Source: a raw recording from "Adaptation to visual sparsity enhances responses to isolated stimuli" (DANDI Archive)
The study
The authors use two-photon microscopy to image genetically targeted neurons of the motion-vision pathways in the optic lobe of living, head-fixed Drosophila viewing light and dark patterns, and ask whether and how these neurons adapt to stimulus sparsity, that is, whether contrast changes are rare and isolated or dense.

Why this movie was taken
It is one of many recordings covering several cell types in the ON (brightening) and OFF (darkening) pathways; it was not chosen for what it shows and may be uneventful. Female, 2-7 days old. SPARC labelling (nSyb-PhiC31; R59E08 SPARC-I-GCaMP6f; R42F06) puts the calcium sensor GCaMP6f in a subset of direction-selective T4/T5 neurons (brighter = more calcium). One plane. Top: fluorescence. Bottom: difference from each pixel's median in the clip (grey none, white brighter, black dimmer). One minute from 11.8 min into a 17 min recording; 195 frames, each averaging 4 raw frames, about 0.31 s apart at the stated 13 frames/s (the file also carries a conflicting rate of 3). Stimuli, their times and the scale are not recorded. Speckle is photon noise; paired black and white edges may be tissue motion; faint stripes may be stray light. Large alignment jumps were undone in 25 raw frames; remaining whole-image jumps are not neural activity. Background subtracted, smoothed.

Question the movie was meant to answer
Does calcium in the labelled T4/T5 neurons change during visual stimulation, and if so where and when?

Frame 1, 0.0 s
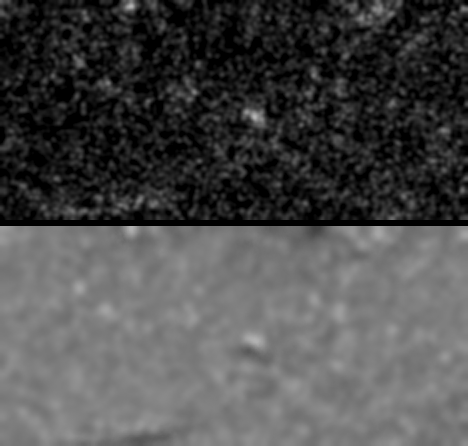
T4 and T5 cells are the fly's first direction-selective motion neurons. From other work, T4 dendrites in the medulla compare ON (brightening) signals from neighbouring columns, while T5 dendrites in the lobula do the same for OFF (darkening). Each cell sends its axon to one of four lobula plate layers, according to its preferred direction. Motion in that direction depolarises the cell, opens voltage-gated calcium channels and brightens GCaMP6f, which follows over some hundred milliseconds, so 0.31 s frames will blur single responses. SPARC leaves many T4/T5 cells unlabelled, so that separate neurites or terminals can be followed. The experiment asks whether their responses depend on how rare or dense the contrast changes are.

At this moment the labelled cells are mostly quiet or barely detectable: one compact patch stands out near mid-field, probably a dendritic arbor or axon terminal, with weaker patches along the upper edge and a faint band at the lower edge. Low resting GCaMP6f fluorescence fits low calcium, though sparse expression and few photons would look the same. The central patch is brighter than its median on one flank and darker on the other, which suggests that the tissue sits slightly displaced rather than that calcium has risen. No visual response can be claimed yet.

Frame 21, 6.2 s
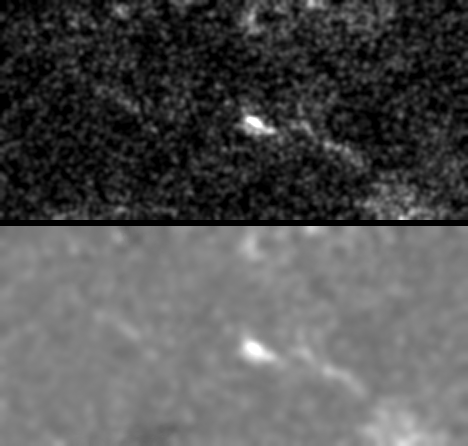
The plane probably swings onto another stretch of labelled T4/T5 neurite between 5.2 and 6.2 s, perhaps with some calcium rise in it. The mid-field patch flickers from the start: it is bright at 0.9-1.8 s, weaker by 3.1 s, bright again at 4.0-4.6 s and almost lost at 5.2 s. A diffuse patch beyond it, perhaps a dendritic arbor or terminal, is then brightest at 5.5 s, a thin, beaded neurite running toward it is clear by 5.8 s, and the mid-field patch, now elongated, becomes the brightest structure so far at 6.2 s.

If these parts belong to one T4/T5 cell, depolarisation that opens calcium channels along it would light them, and there is little of the paired dark edge expected from sideways motion. However, the plane does not show continuous connections, and the patch nearly doubles or loses a third between successive frames while its outline changes. Faint traces of the neurite also appear at 5.2 s just as the patch fades. Movement in depth, bringing different processes into focus, is at least as likely as calcium. Without stimulus times, this activity cannot be called a visual response.

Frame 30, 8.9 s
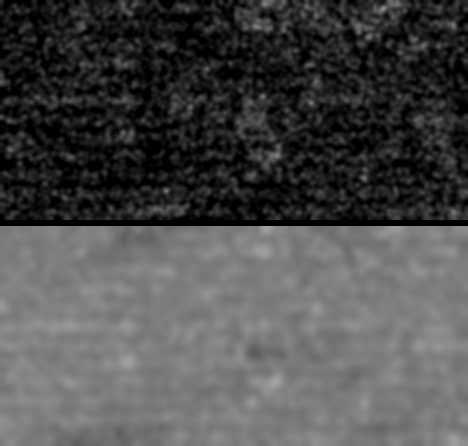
The labelled T4/T5 processes probably move in and out of the focal plane over these 2.7 s, so the fading at 8.9 s cannot be read as calcium being cleared. The neurite and the diffuse arbor- or terminal-like patch beyond it disappear by 6.5 s, when the mid-field patch also dims. At 6.8 s the patch alone is bright again, now with a short, bright piece of process beside it. Neurite and diffuse patch return at 7.4 s as the mid-field patch dims, and are faint again by 8.0 s. GCaMP6f can follow separate transients about a second apart, but movement in depth more simply explains why different parts take turns, change shape and sometimes vanish within a frame or two.

By 8.9 s the mid-field patch falls below its median, with only faint signal beside it, which fits displacement or defocus. The neurite and diffuse patch appear together at 6.2 and again at 7.4 s, so they may share a depth or belong to one cell, and a real calcium change could still be mixed in.

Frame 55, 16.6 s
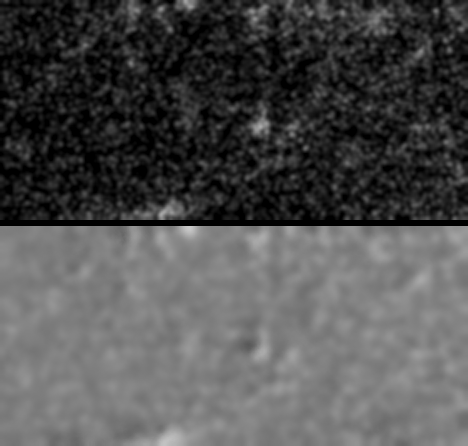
The labelled T4/T5 processes probably drop out of the focal plane together and come back, the mid-field process perhaps with some calcium rise on its return. From about 9.2 to 10.8 s the mid-field process is below its median while the lower-edge band and the upper-edge patches are weak too. In other work, null-direction motion suppresses or hyperpolarises T4/T5 cells (PMC6917495), but with resting calcium already low, that would hardly erase a process, still less separate cells at once. Band and process are both back by 11.7 s.

The process is compact at 14.2 s, brightest at 15.1 s with a second short piece lit beside it, forked at 15.4 s, and dimmer by 16.0-16.6 s, when a dark flank lies beside it. At 14.2-15.4 s it brightens with little dark flank, as a calcium transient would. But the second piece comes and goes within a frame or two and the outline keeps changing, so movement remains the simpler account. A pinpoint beside the process at 14.2 s is too sharp and brief to call a neurite. Stripes at 10.2 s may be stray light but give no stimulus time.

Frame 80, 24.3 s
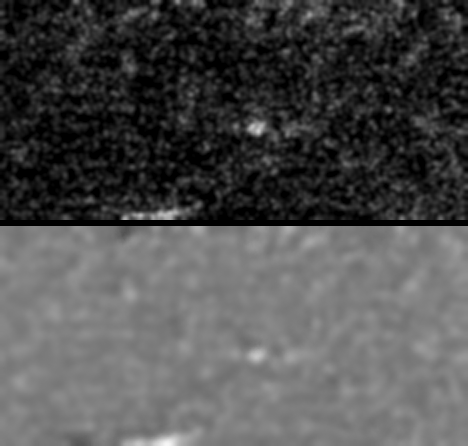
The labelled T4/T5 processes probably keep crossing the focal plane. The mid-field patch fades by 17.2 s, is compact and bright at 18.5 s, and fades again by 19.1 s. It recovers at 19.7-20.0 s and is lost, below its median, at 20.3 s, when the lower-edge band is nearly gone as well. GCaMP6f could follow transients about a second apart, but the patch changes between compact and blurred each time, which points to focus.

A common visual drive could make separate cells fall together, but it would not explain why one hazy cluster at the upper edge persists at 20.3 s while the patch, the band and the other upper-edge patches are weak. A tilt or shift in depth would. Patch and band are both visible again by 21.8 s, though the coupling is loose: at 23.7 s the patch is lost once more. At 24.3 s the patch becomes compact and the band thin and crisp, both above their medians, which fits sharper focus. A calcium rise in both could add to this, but the single plane cannot separate the two, and no visual response is established.

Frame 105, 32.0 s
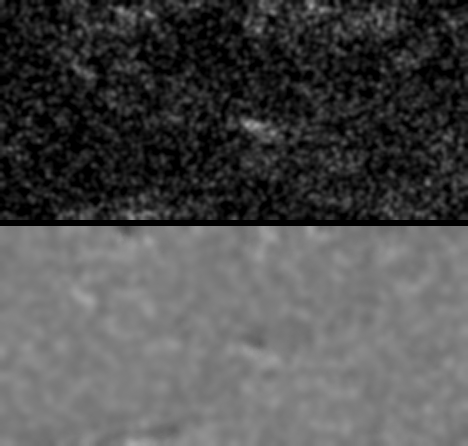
The labelled T4/T5 processes probably keep shifting through the focal plane, with the largest change at 25.5 s. At 24.6 s the mid-field patch is briefly very bright, and a neurite with its diffuse end patch shows at 24.9 s. By 25.5 s patch and band have faded and several compact spots at the upper edge, perhaps axon terminals or small cell bodies, are among the brightest signals so far. The largest spot stays bright or flickers until 27.1 s, and the group is back at 28.6-28.9 s and around 30.2 s. The mid-field patch returns at 26.2 s while the spots are still bright, so the two do not simply exclude each other.

From 25.5 s on, the upper-edge cells are seen more often than before. That could be a slow drift that brings them nearer the plane, or higher calcium in those cells. Patch and band vary loosely: the patch is bright and elongated at 28.3 and 29.5 s, then weak at 30.8 s as the band sharpens. Calcium alone would not sharpen a band. By 32.0 s the patch is dimmer, with a dark flank, and no visual response is established.

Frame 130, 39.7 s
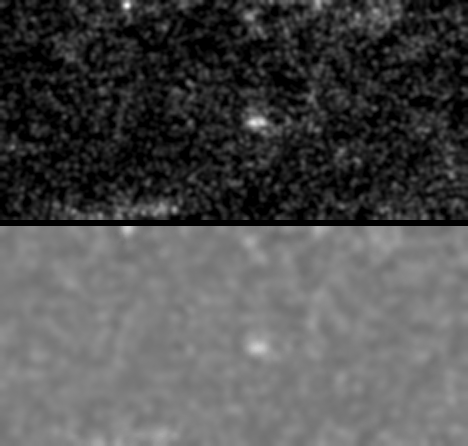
The mid-field T4/T5 process gives its strongest candidate for a calcium rise in this interval at 36.6-37.2 s, but refocusing could still account for it. Everything is weak at 32.3-32.6 s. The process is dim at 34.5 s, bright at 34.8 s together with an upper-edge spot, and fades again by 36.0-36.3 s. At 36.6 s it doubles within one frame and a second short piece lights beside it. Both stay visible through 37.2 s, when a third fragment shows below them, and the process is back near its median by 37.5 s. Calcium entering a depolarised arbor could light such branches or varicosities together for about a second.

However, the process changes from broad to compact while the lower-edge band sharpens, and both are weak by 38.5 s, which favours a shared shift in depth. By 39.7 s the process is compact and bright again, while the band returns only modestly.

The upper-edge spots are bright with the process at 34.8 s but without it at 36.3 s. Tilt, sideways movement across the edge or independent calcium changes could produce that mixture. No visual response is established.

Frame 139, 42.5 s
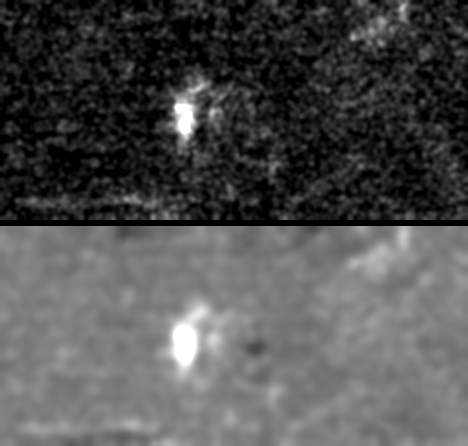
A labelled T4/T5 cell probably undergoes a large calcium rise by 42.5 s, although the tissue shifts at the same time. An elongated body, with a short process leaving one end and a small varicosity-like spot beside it, goes within one frame from near background to the brightest structure so far, at least seven times brighter. It lies where a faint, hazy patch showed at 40.9 s, so the cell was probably already close to the plane and dim. In other flies of this study with the same labelling, T4/T5 processes brighten about 6- to 16-fold and often within a few frames, so the size and speed fit GCaMP6f.

Movement is mixed in. At 42.2 s everything fades, the usual mid-field site falls below its median, and at 42.5 s the lower-edge band lies farther inward. A fresh depth with more sensor could therefore still explain part of the change.

Earlier, the mid-field process fades at 40.0 s and is below its median at 40.9 s, just when an upper-edge cluster is bright. It nearly triples in one frame at 41.2 s, with a neighbouring piece, and is near its median again by 41.8 s. Such a swap fits refocusing better than a transient. No stimulus link can be made.

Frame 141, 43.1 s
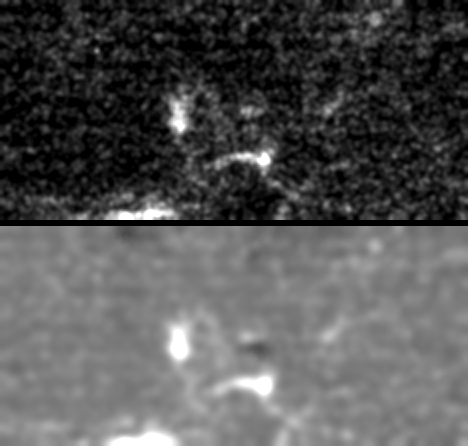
Calcium probably rises in a second labelled T4/T5 process just as the first begins to dim. By 43.1 s a thin, curved neurite ends in a bright swelling, with a fainter branch continuing beyond it, as an axon entering a varicosity or a branch point would. Only a faint smudge marked the swelling at 42.5 and 42.8 s, and a dim hook of process stood near there at 40.9 s, so it was probably close to the plane but low in calcium.

The bright body peaks at 42.8 s, rounder than before, and has lost roughly a third of its signal by 43.1 s while staying close to where it was; its short end process fades faster. Motion crossing the visual field would recruit neighbouring T4/T5 cells in turn like this, because their columns map visual space, and in another fly of this study bodies, neurites and arbors do light in sequence.

The plane is also moving. The body's outline changes, the usual mid-field site stays below its median, and the lower-edge band jumps outward and becomes very bright at the edge itself. Refocusing could therefore contribute to both changes, and no stimulus time is known.

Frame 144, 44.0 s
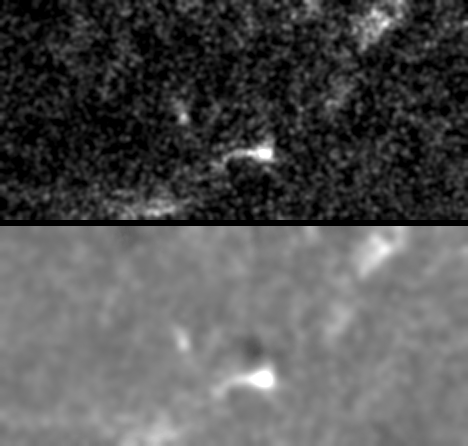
The calcium rise in the labelled neurite probably peaks and starts to clear while the cell stays in place. Neurite and swelling are brightest at 43.4-43.7 s, when a short process rises from the swelling and fine processes leave it. By 44.0 s the thin neurite has lost about half its signal and the swelling much less, as expected if thin processes, with more membrane per volume, clear calcium sooner. Their position and shape hardly change, which a plane drifting through tilted tissue would not readily give. The bright body, also nearly in place, shrinks to a small spot as it goes on fading from its peak at 42.8 s.

Other cells follow in order: an oblique process beyond the swelling peaks at 43.7 s, and a cluster farther toward the upper edge at 44.0 s. Such a sequence fits motion sweeping across the cells' receptive fields, although that is a guess without stimulus times.

The far end of the neurite also continues dimly toward the lower-edge band, so the band may belong to the same cell. Some movement persists, because the swelling's neighbour, the usual mid-field site, is still empty.

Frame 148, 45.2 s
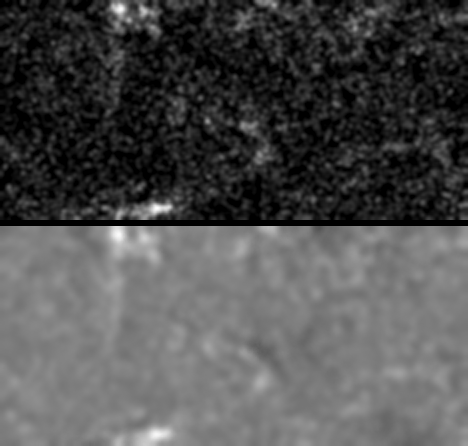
Calcium probably finishes clearing from the labelled neurite and swelling, whose signal falls smoothly from 44.0 s to a faint trace by 44.6-44.9 s. They fade in place, as GCaMP6f would after a transient, and the body beside them has also returned to a faint haze. The neurite and body were each above half their peak for little more than a second, similar to T4/T5 responses in other flies of this study.

As they fade, a pair of bright spots comes up at the upper edge at 44.3 s and the lower-edge band tightens from diffuse to crisp, so depth is changing as well. The spots could also be the next cells to respond, but they nearly vanish at 44.9 s and return by 45.2 s, now with a faint, thin process running inward, perhaps an axon or dendritic stalk serving terminals or an arbor.

At 44.9 s a small patch beside the usual mid-field site appears together with a faint trace of the neurite, and at 45.2 s a dim, bent process seems to join that site to the swelling. They may be neighbouring parts of one cell. No stimulus time is known, so this activity cannot yet be called visual.

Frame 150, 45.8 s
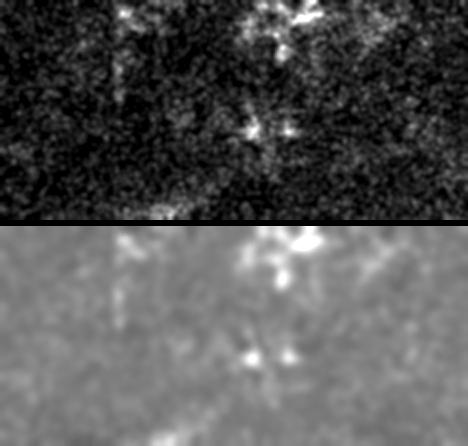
A labelled T4/T5 arbor probably comes into view at the upper edge by 45.8 s, perhaps with a calcium rise. It appears within one frame of the weak signal at 45.5 s, as branched processes around a darker gap, with a bright body and a knob-like swelling, as an arbor with varicosities would look. Two compact spots near the usual mid-field site also stand out: one was already faintly present at 45.5 s, the other brightens again at the site of the usual process.

The thin process running inward from the neighbouring upper-edge spots strengthens at 45.5 s and keeps almost the same position at 45.8 s, so a large sideways slide is unlikely. A transient in one cell or several could light arbor and spots together. However, the lower-edge band turns diffuse and the dim bent process near the mid-field site gives way to a small haze below the spots as they appear, which favours further tilt or depth change. That haze sits where the neurite's swelling was, so a link between swelling and mid-field site remains possible. No visual response is established.

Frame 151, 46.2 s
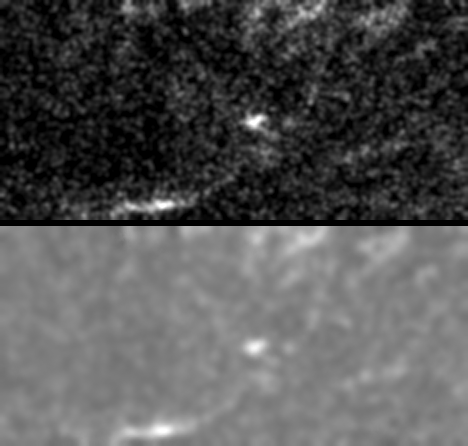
The labelled T4/T5 processes probably shift again, both inward and in depth, so that the arbor at the upper edge leaves focus and the lower-edge band enters it. By 46.2 s the arbor is only a diffuse haze without its bright body or knob, and the thin process running inward from the neighbouring spots is gone. GCaMP6f decay could dim an arbor in 0.31 s, but the band sharpens into a thin, beaded line as this happens. The band and the brighter mid-field spot also both move slightly toward the upper edge. My suggestion of a calcium rise in the arbor at 45.8 s therefore looks weaker.

The band now shows a faint, oblique extension toward the mid-field site, as an axon or other neurite would. It fades before a dim patch below the spot, so they may belong to one cell, but continuity is not shown. The spot stays bright while its partner nearly vanishes; retained calcium or retained focus could explain this. No visual response is established.

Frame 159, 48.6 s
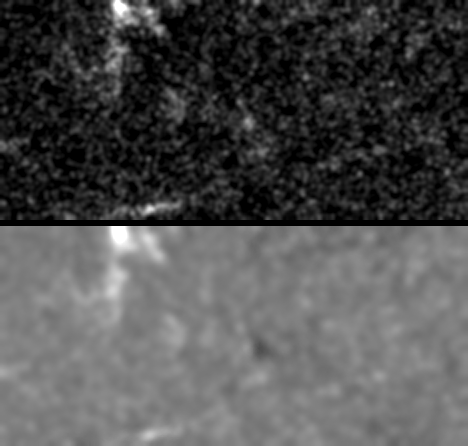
The paired mid-field spots probably belong to one branched T4/T5 arbor, and they give a fair but unproven candidate for a brief calcium rise. The pair is blurred at 46.5 s, returns by 47.1 s and stays bright in nearly fixed positions through 48.0 s, then is almost lost by 48.3 s. GCaMP6f could rise and decay that fast, and the lower-edge band stays bright and crisp at 48.3 s, so defocus of the whole plane does not explain the loss. The upper-edge arbor brightens with the pair at 47.4-48.0 s and fades with it, so they share either a calcium rise or a depth. Tilt could still produce this.

At 47.4 s faint processes from the two spots converge below them, toward the band's oblique extension, and at 48.0 s a thin process runs down from between them. The extension reappears at 47.4 and 48.3 s, which strengthens the case for a real neurite, but a gap remains.

An upper-edge body with a process running inward, probably seen before, is bright at 47.1 s, dims at 47.4-47.7 s as the spots brighten, and is bright again at 48.6 s. The band is weaker at 47.1 and 48.6 s, which favours a recurring depth over repeated calcium transients. No visual response is established.

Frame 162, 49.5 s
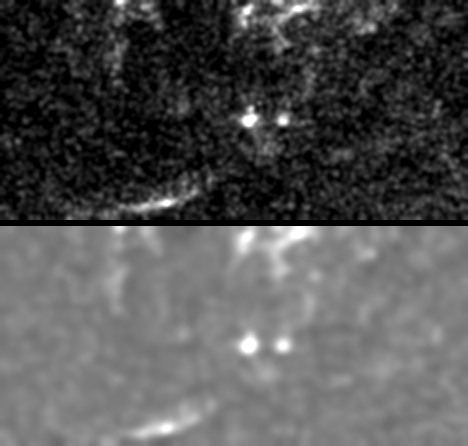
The labelled T4/T5 arbor at the upper edge and the paired mid-field spots probably return to focus together, perhaps with a calcium rise in both. At 48.9 s only blurred patches mark the pair's site. By 49.2 s the spots are back but smeared, and the arbor is a haze. By 49.5 s the spots are compact and bright, and the arbor's branches are clear. Calcium entry could brighten both over these 0.6 s, but the sharpening outlines, and the fading of the neighbouring upper-edge body with its inward process, favour a recurring depth.

The same pairing appeared at 45.8 and 47.7 s. The lower-edge band was diffuse the first time but is now crisp and brighter, so its defocus at 45.8 s does not strongly rule out a shared calcium rise.

The band's oblique extension reappears but still stops short of the haze below the spots. Faint fragments also run from the arbor toward the dimmer spot, so the two spots could belong to different cells. No visual response is established.

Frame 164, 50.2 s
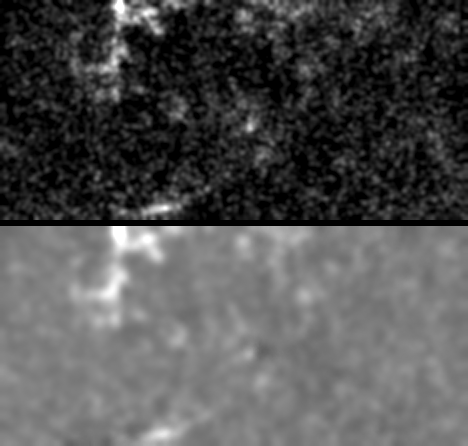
The labelled T4/T5 cells probably pass into another recurring depth, where the upper-edge body and its inward process replace the paired mid-field spots. At 49.8 s the spots smear and lose about a third of their signal, and by 50.2 s one is gone and the other is faint. The arbor above them turns to haze. GCaMP6f decay could dim them this fast but would not smear their outlines, so calcium clearance can be only part of the change.

The inward process, already faint at 49.5 s, shows a bright bend and side branch at 49.8 s. By 50.2 s its upper-edge body is bright, with a forked neighbour, and the process carries several short branches. It therefore looks more like an arbor than the plain axon or stalk I first suggested. A calcium rise in that cell could contribute, but the bend sharpens before the body, as expected if tilted tissue crosses the plane.

The lower-edge band thickens at 49.8 s and then becomes short, thin and nearer the edge, which also fits movement. Opposite direction preferences could make cells alternate, but no visual response is established.

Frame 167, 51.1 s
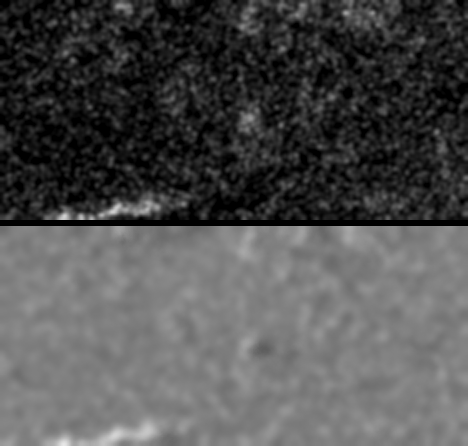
The labelled upper-edge T4/T5 arbor probably leaves the focal plane over these 0.9 s, with some calcium clearance possible. At 50.5 s its body is still bright and rounder, but the inward process has dimmed and changed form: two thin limbs now converge in a V. By 50.8 s only fragments of them remain and the body is fading; by 51.1 s it is nearly lost.

GCaMP6f could decay this fast, and thin neurites, with more membrane per volume, may clear calcium before a thicker body. Decay would not expose a new limb, however. The process also sharpened before the body on arrival, so tissue sweeping onward through the plane fits both. The short branches I described at 50.2 s may therefore be sections of longer neurites.

The lower-edge band nearly disappears by 50.8 s, then returns longer and jagged at 51.1 s as the mid-field spot blurs beside a dark flank. A calcium rise in the band is possible, but its changed outline favours another depth. No visual response is established.

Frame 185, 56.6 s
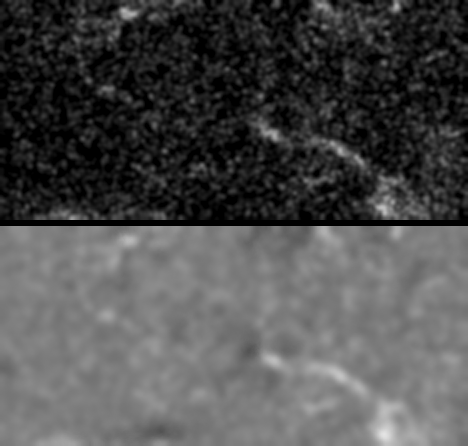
The labelled mid-field T4/T5 processes probably belong to one cell, whose neurite enters the plane again and again. Already at 51.4-51.7 s the mid-field body is bright, with a thin neurite curving from it toward a diffuse patch near the lower edge, probably an arbor or terminal. Weaker versions return at 54.2-54.5 s. At 55.7 s body and a short process almost join, and by 56.6 s the body has dimmed to a narrow end while neurite and end patch are at their clearest. The same neurite and patch were seen at 6.2 s. Calcium could spread along it, but a body that is bright at 51.4 s and below its median at 56.6 s, with the neurite lit both times, points mainly to refocusing.

In between, a different set takes over: the pair, band, upper-edge arbor and V-shaped limbs are bright together at 52.6-52.9 s and nearly gone by 53.8 s. The neurite is absent then, and at 54-57 s, when it is present, arbor and band are mostly weak. Such alternation between two whole sets of processes is what a plane moving between two depths would show. A shared calcium transient at 52.9 s is possible, but no visual response is established.

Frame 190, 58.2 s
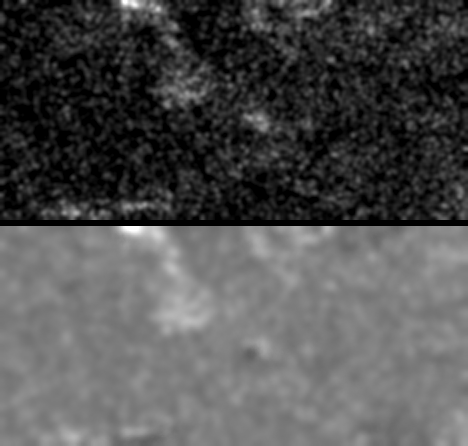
The labelled T4/T5 neurite probably leaves the focal plane in a large tissue jump, as another cell's process enters it, perhaps with some calcium rise in the newcomer. The neurite breaks into fragments at 56.9 s and blurs at 57.2 s, while its diffuse end patch persists. Thin neurites may clear calcium faster than an arbor, but by 57.5 s the mid-field body is nearly lost too, and it returns within one frame, which favours displacement. The upper part of the field was not fully imaged at 57.2-57.5 s because of the jump, so the onset of activity there cannot be timed. The neurite does not return clearly with the body.

Near the upper edge, a hazy patch appears by 57.8 s; by 58.2 s it is brighter and a process links it to a bright body at the edge, as a neurite ending in an arbor or terminal would look. Calcium entry could light all three together, but the lower-edge band sharpens as they appear, so a new depth just after the jump remains simpler. No visual response is established.

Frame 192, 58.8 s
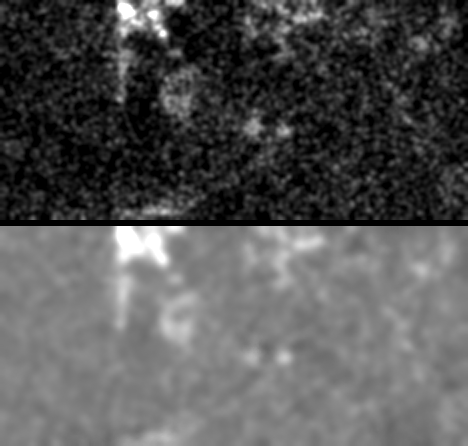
The labelled upper-edge T4/T5 cell probably comes further into the focal plane, perhaps with a calcium rise, exposing a branched neurite. By 58.5 s its bright body carries two inward limbs: a thin one that ends freely, and a thicker one that runs into the hazy patch, which narrows and brightens. By 58.8 s the body is brighter still, the thicker limb has shortened to beads with a gap before the patch, and the thin limb is straighter and crisper.

Calcium entry could raise body and limbs together, and the body's steady brightening over 0.6 s fits that. But the limb breaks up as the body brightens, and the mid-field pair sharpens from blur into two compact spots, so refocusing remains simpler.

The patch now looks like an incomplete ring. GCaMP6f is largely excluded from nuclei, so this could be a cell body on its neurite rather than the arbor or terminal I suggested at 58.2 s, although neurites around an unlabelled gap would look similar. No visual response is established.

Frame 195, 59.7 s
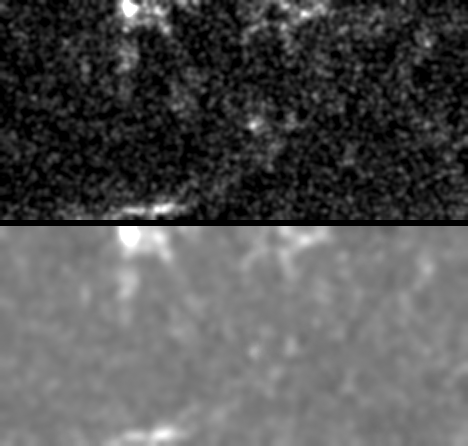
The labelled upper-edge T4/T5 cell keeps a bright body to the end of the clip while its finer processes fade, which fits either partial defocus or calcium clearing first from thin neurites. The body shrinks at 59.1 s, having lost about a quarter of its signal, and then holds through 59.7 s, while its thin limb fades to a short, blurred stub. Other structures peak in turn: the mid-field pair is compact at 59.1 s, smeared at 59.4 s and reduced to one small spot by 59.7 s, when the lower-edge band becomes bright and crisp. That order fits tilted tissue sweeping through the plane better than one shared transient, though separate cells could also fire in sequence.

The ring-like patch breaks into a curl at 59.1 s and is only haze by 59.7 s, so my cell-body reading at 58.8 s is weaker; neurites around a gap would fit as well. A faint trace of the band's oblique extension returns, still without a clear join to the pair.

As the clip ends, a calcium rise in this body remains possible, but it started just after a large tissue jump and cannot be separated from a new depth or tied to a stimulus.

